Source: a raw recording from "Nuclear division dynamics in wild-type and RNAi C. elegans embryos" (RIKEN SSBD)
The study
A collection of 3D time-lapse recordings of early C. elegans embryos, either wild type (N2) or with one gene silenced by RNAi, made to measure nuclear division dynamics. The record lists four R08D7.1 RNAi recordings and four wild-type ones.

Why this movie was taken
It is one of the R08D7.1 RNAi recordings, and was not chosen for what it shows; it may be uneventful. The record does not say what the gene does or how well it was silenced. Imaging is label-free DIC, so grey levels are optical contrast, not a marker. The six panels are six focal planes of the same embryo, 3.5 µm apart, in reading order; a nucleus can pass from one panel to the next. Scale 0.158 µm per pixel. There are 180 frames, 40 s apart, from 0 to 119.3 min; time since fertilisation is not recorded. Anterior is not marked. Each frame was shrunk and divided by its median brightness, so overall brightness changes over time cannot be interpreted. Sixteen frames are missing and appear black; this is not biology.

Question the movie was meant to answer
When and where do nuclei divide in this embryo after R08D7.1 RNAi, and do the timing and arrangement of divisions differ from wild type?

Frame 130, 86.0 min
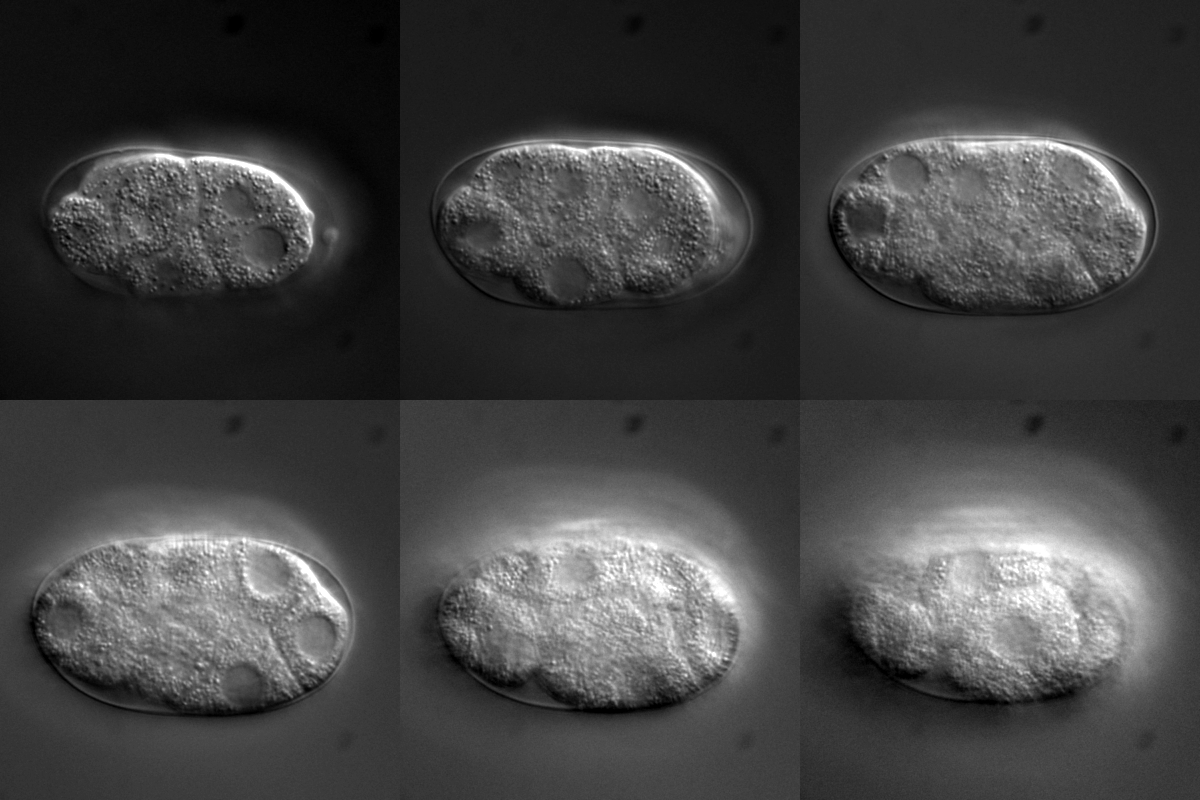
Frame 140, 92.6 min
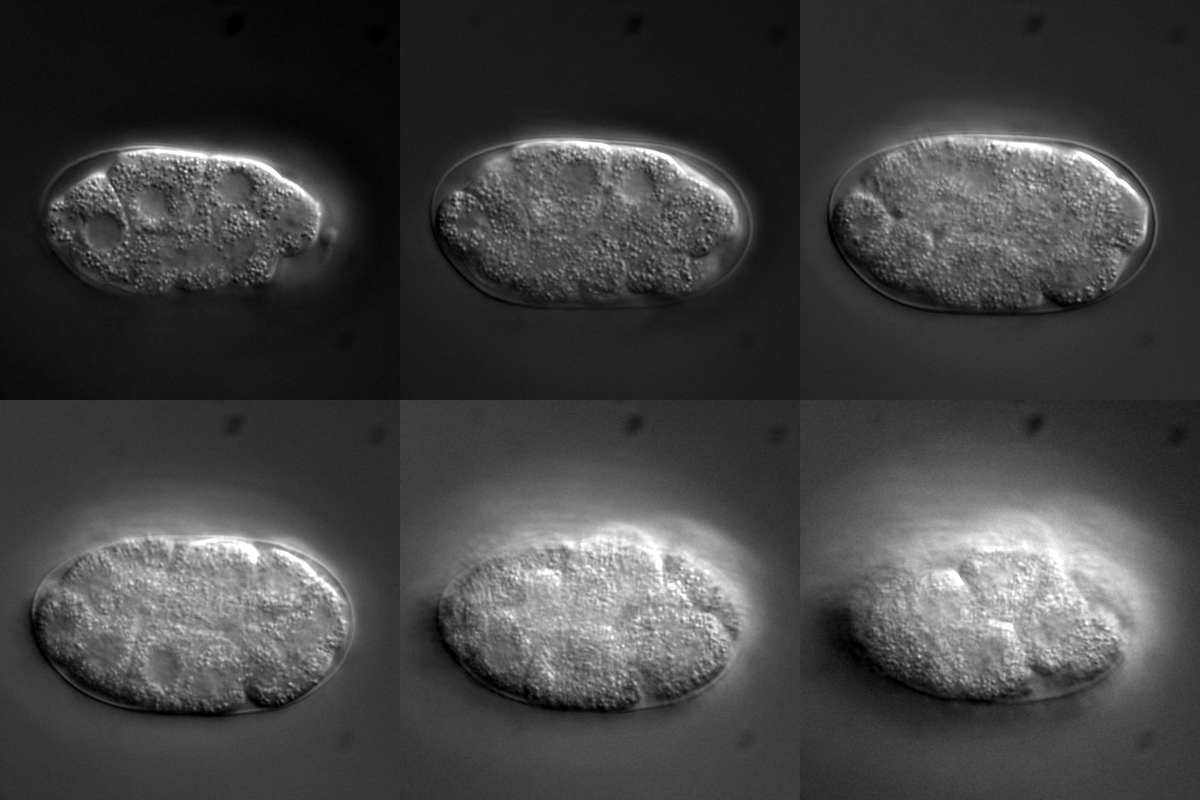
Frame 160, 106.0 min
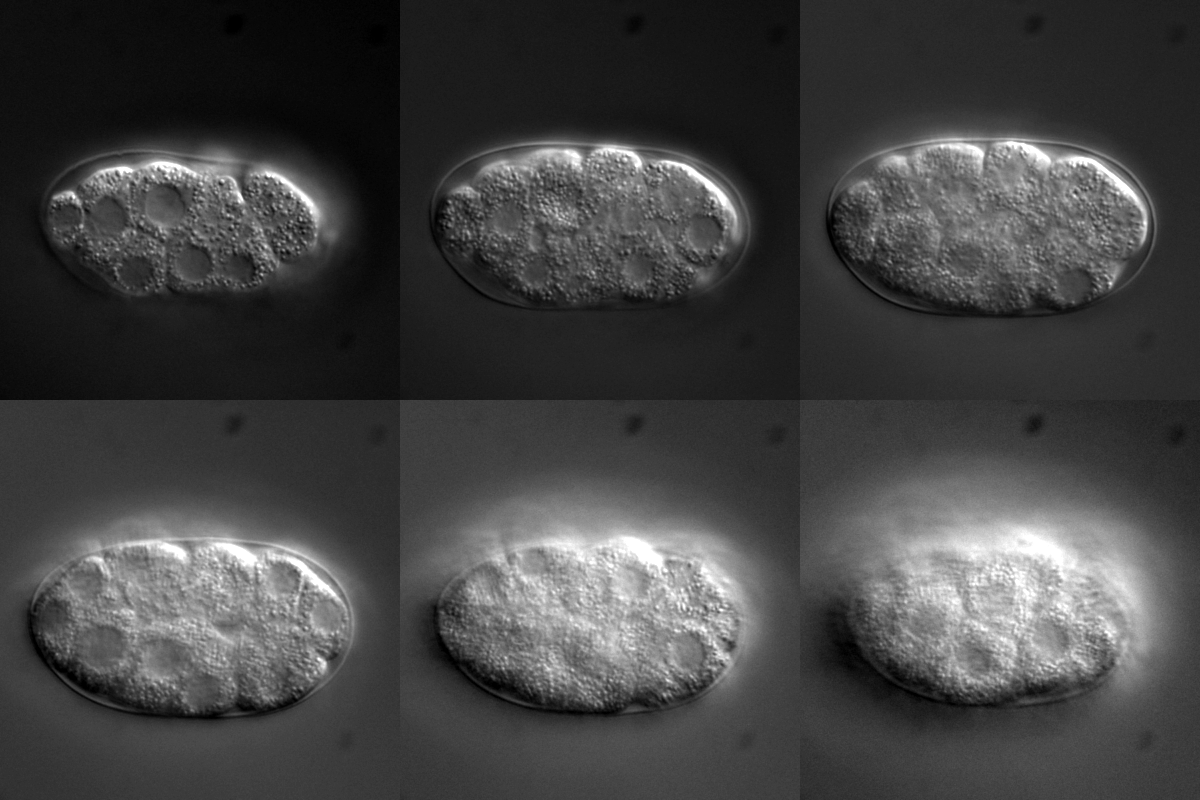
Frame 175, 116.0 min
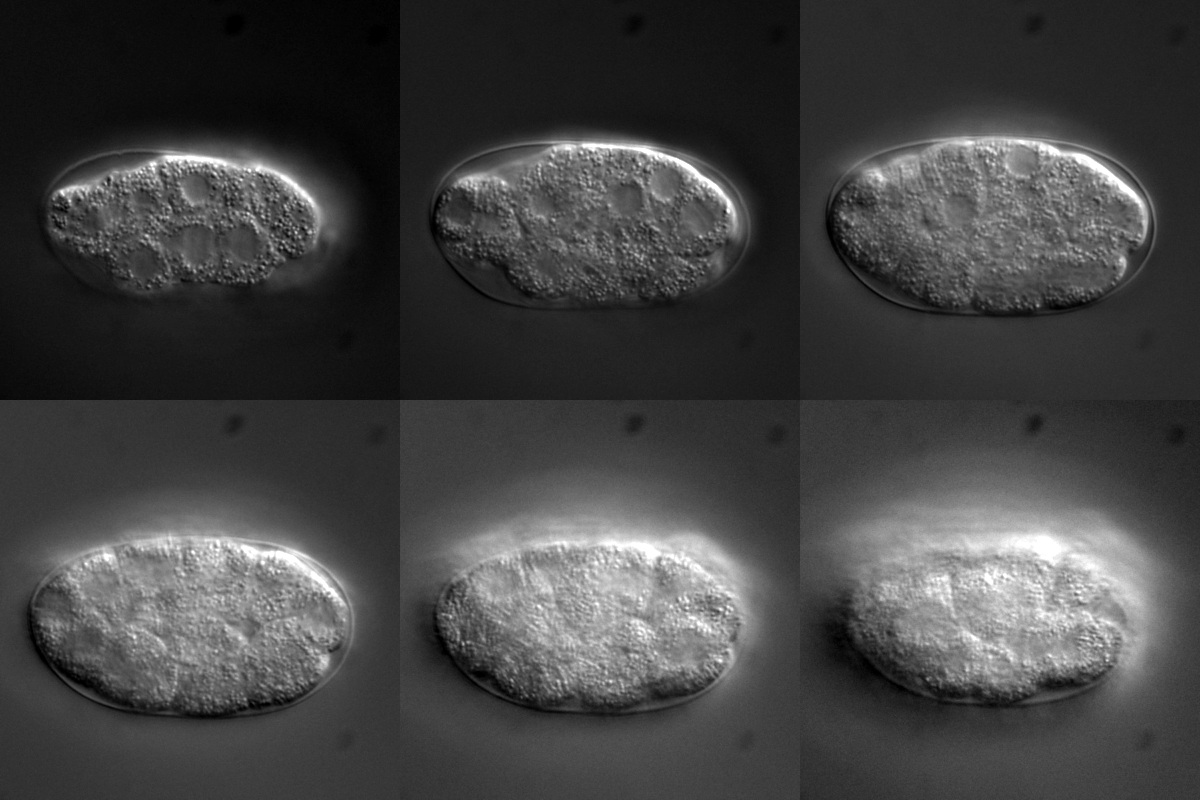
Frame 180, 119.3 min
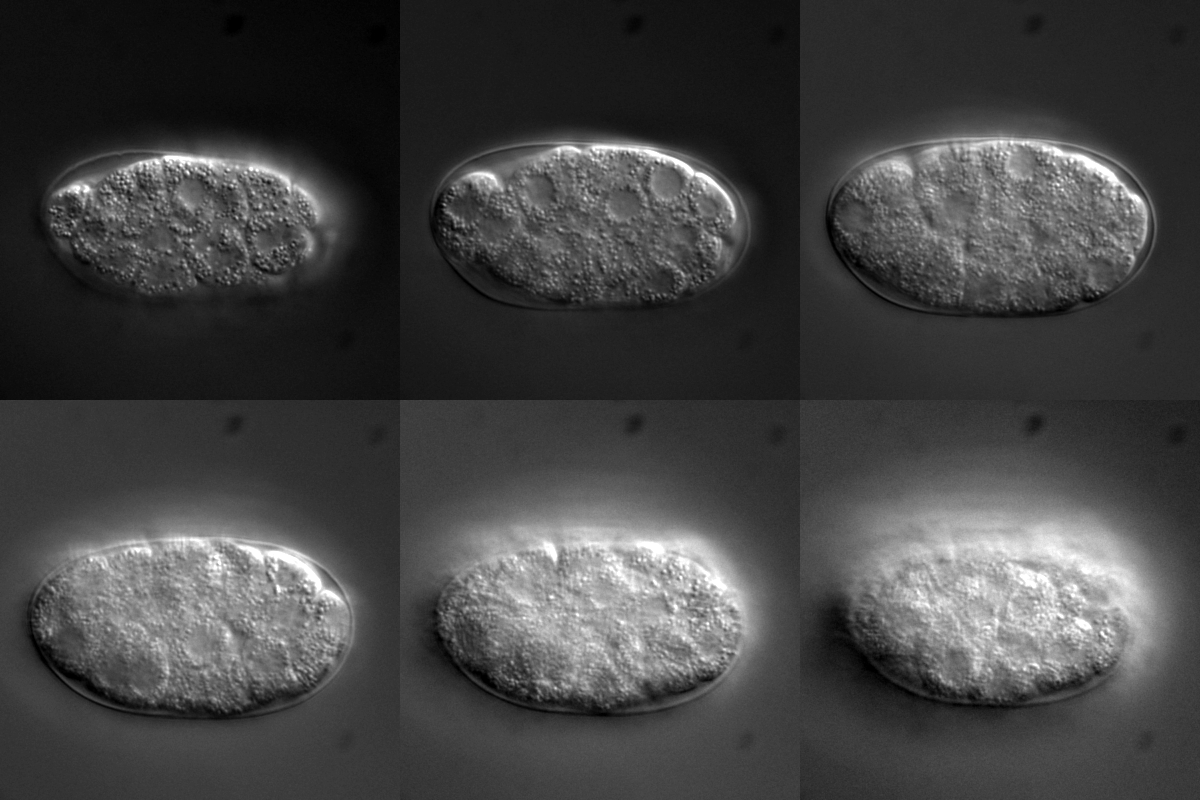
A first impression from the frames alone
No ingression of the presumed E daughters, which divide while still at the surface. In the frames, these nuclei stay in the shallowest planes before, during and after their division. No smaller exposed surface, and no covering by neighbours, can be made out. Wild-type E daughters normally move inside before dividing. Inference: either internalisation fails, perhaps with weakened gut fate, or the early division pre-empts it because mitotic rounding competes with apical constriction. Timing and position are separate defects and may have separate causes. Late or partial ingression after 119 min cannot be excluded.

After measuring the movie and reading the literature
Gut precursor cells divide before moving inside
In 2 of 2 gene-silenced worm embryos that could be followed, the gut-precursor cells divided near the surface about 29-34 minutes after birth, whereas in the single untreated embryo followed, one such cell was central and divided after about 39 minutes.

Three things the claim needs could not be tested: whether a thin neighbour covers the cells above the shallowest plane, whether they still have gut fate, and whether early mitosis or fate loss is the cause. There is also only one scored wild type.

In C. elegans the two daughters of the gut founder cell E normally pause, sink inward and then divide. In this movie I traced them by eye from the four-cell stage. EMS lies in the shallow planes, so the embryo is seen ventral side up. E divides at frames 121-123, almost together with MS. Ea and Ep then lie in the shallowest plane, beside P4, for about 28 minutes and enter mitosis there, Ea at frames 165-168 and Ep at 167-171. This is 2 of 2 cells. Texture by depth agrees in 6 of 8 samples, two narrowly, and disagrees in two. About 3 micrometres remain above the nuclei by estimate. Fate of the daughters after division was not followed.

In the wild type, the presumed Ea is 15-16.5 micrometres from the outline by about 19 minutes after birth and divides after about 39 minutes. Its sister Ep is less deep, 8-11.5 micrometres, and was not timed. In RNAi embryo 080514_03, Ea and Ep divide after about 30 and 34 minutes at 6-10 micrometres. Ea moved inward slightly, and the Ep distances overlap wild type. So 2 of 2 scorable RNAi embryos show early division near the surface and 0 of 1 wild type does; the clear depth difference concerns Ea.

The panels are raw single planes, not projections or averages, so superposition did not create this. Coarse planes and the missing volume above z1 could hide a thin cover or a small inward shift. Black frames cost at most 1-2 frames of timing; frame 170 falls in Ep mitosis. None of this produces a cycle shorter by 5-10 minutes.

Both RNAi embryos have a slightly longer E cycle than wild type but a shorter Ea/Ep cycle, which argues against general slowness. The daughters still take longer than MS daughters, so any change of programme is partial. A weakened E programme is my preferred inference (about 0.5), because embryos that fail to make intestine show the same pair of changes (PMC4152275). Mitosis pre-empting ingression (about 0.25) and a contractility defect remain open.

The record reports no phenotype, and searches found nothing on this gene here. The phenotype is known; only a link to R08D7.1 might be new. The unscored wild types and RNAi 070718_02 should be lineaged first, then gut granules and an end-3 reporter scored.

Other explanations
1. Early mitosis pre-empts internalisation: about 0.25. For: both cells round up near the surface. Against: in the main movie they stayed shallow for about 28 min of interphase; wild-type Ea was central by about 19 min after birth. Slow ingression below the 3.5 um plane spacing is not excluded. PMC4152275 finds normal E cycle timing not essential for gastrulation, which concerns the reverse dependence only weakly. The laser-delay test cannot be run here.
2. Separate contractility or adhesion defect plus an independent timing defect: about 0.1, untestable in DIC.
3. Slow or sick embryo, or delayed ingression through general slowness: about 0.05 alone; it predicts longer, not shorter, Ea/Ep cycles.
4. Mounting and lack of planes above z1, or normal embryo-to-embryo variation given a single wild type: about 0.05. Mounting does not explain the timing; _03 is seen from the side.
5. Misidentified cells: about 0.05; traced from EMS in the main movie, with P4 beside Ep. Identity is less certain in wild type (presumed Ea could be confused with MSp at f86-95).

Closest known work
PMC4152275 (opened, passages read) is the nearest. Wild-type Ea/Ep take 40-42 min against 22-24 for MSa/MSp and ingress first, at the 26-cell stage; in mutants that fail to make intestinal cells 'E daughters tend to divide earlier than E daughters in wildtype embryos, and they do not initiate gastrulation'. Same pair of changes; differs in gene (skn-1, med-1/2, end-1/3, P2-EMS signalling) and in having gut markers. Left as new: only the possible link to R08D7.1.
PMC3583717 (opened, passages read): normal Ea/Ep internalisation with P4 and a covering rosette.
PMC4132184 (opened): spliceosome interactors; R08D7 not found.
PMC7252400 and PMC7371654 (abstracts only): endoderm specification; lineaged RNAi of 65 genes, gene list not checked.

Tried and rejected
In-plane distance in the main movie (8.9-11.2 um) is not a depth measure, since the ventral surface lies above z1. In-plane distance does not separate RNAi from wild-type Ep (7.6-9.6 against 8.3-11.5 um). Texture by depth failed in 2 of 8 main samples and, for Ep in _03, was lower in z6 than z1 in all 4 samples because of deep blur. RNAi _03 Ea tracking after f139 jumps and was not used. RNAi 080514_02 has first cleavage after f50 and too few cells by f170. Wild type 030214_04 was seen only as a coarse sheet; pictures asked for in checks were not shown. Division axis (long axis for Ea here) has no control measurement. The first reader's window starts at f155, but the shallow position dates from birth at f123.

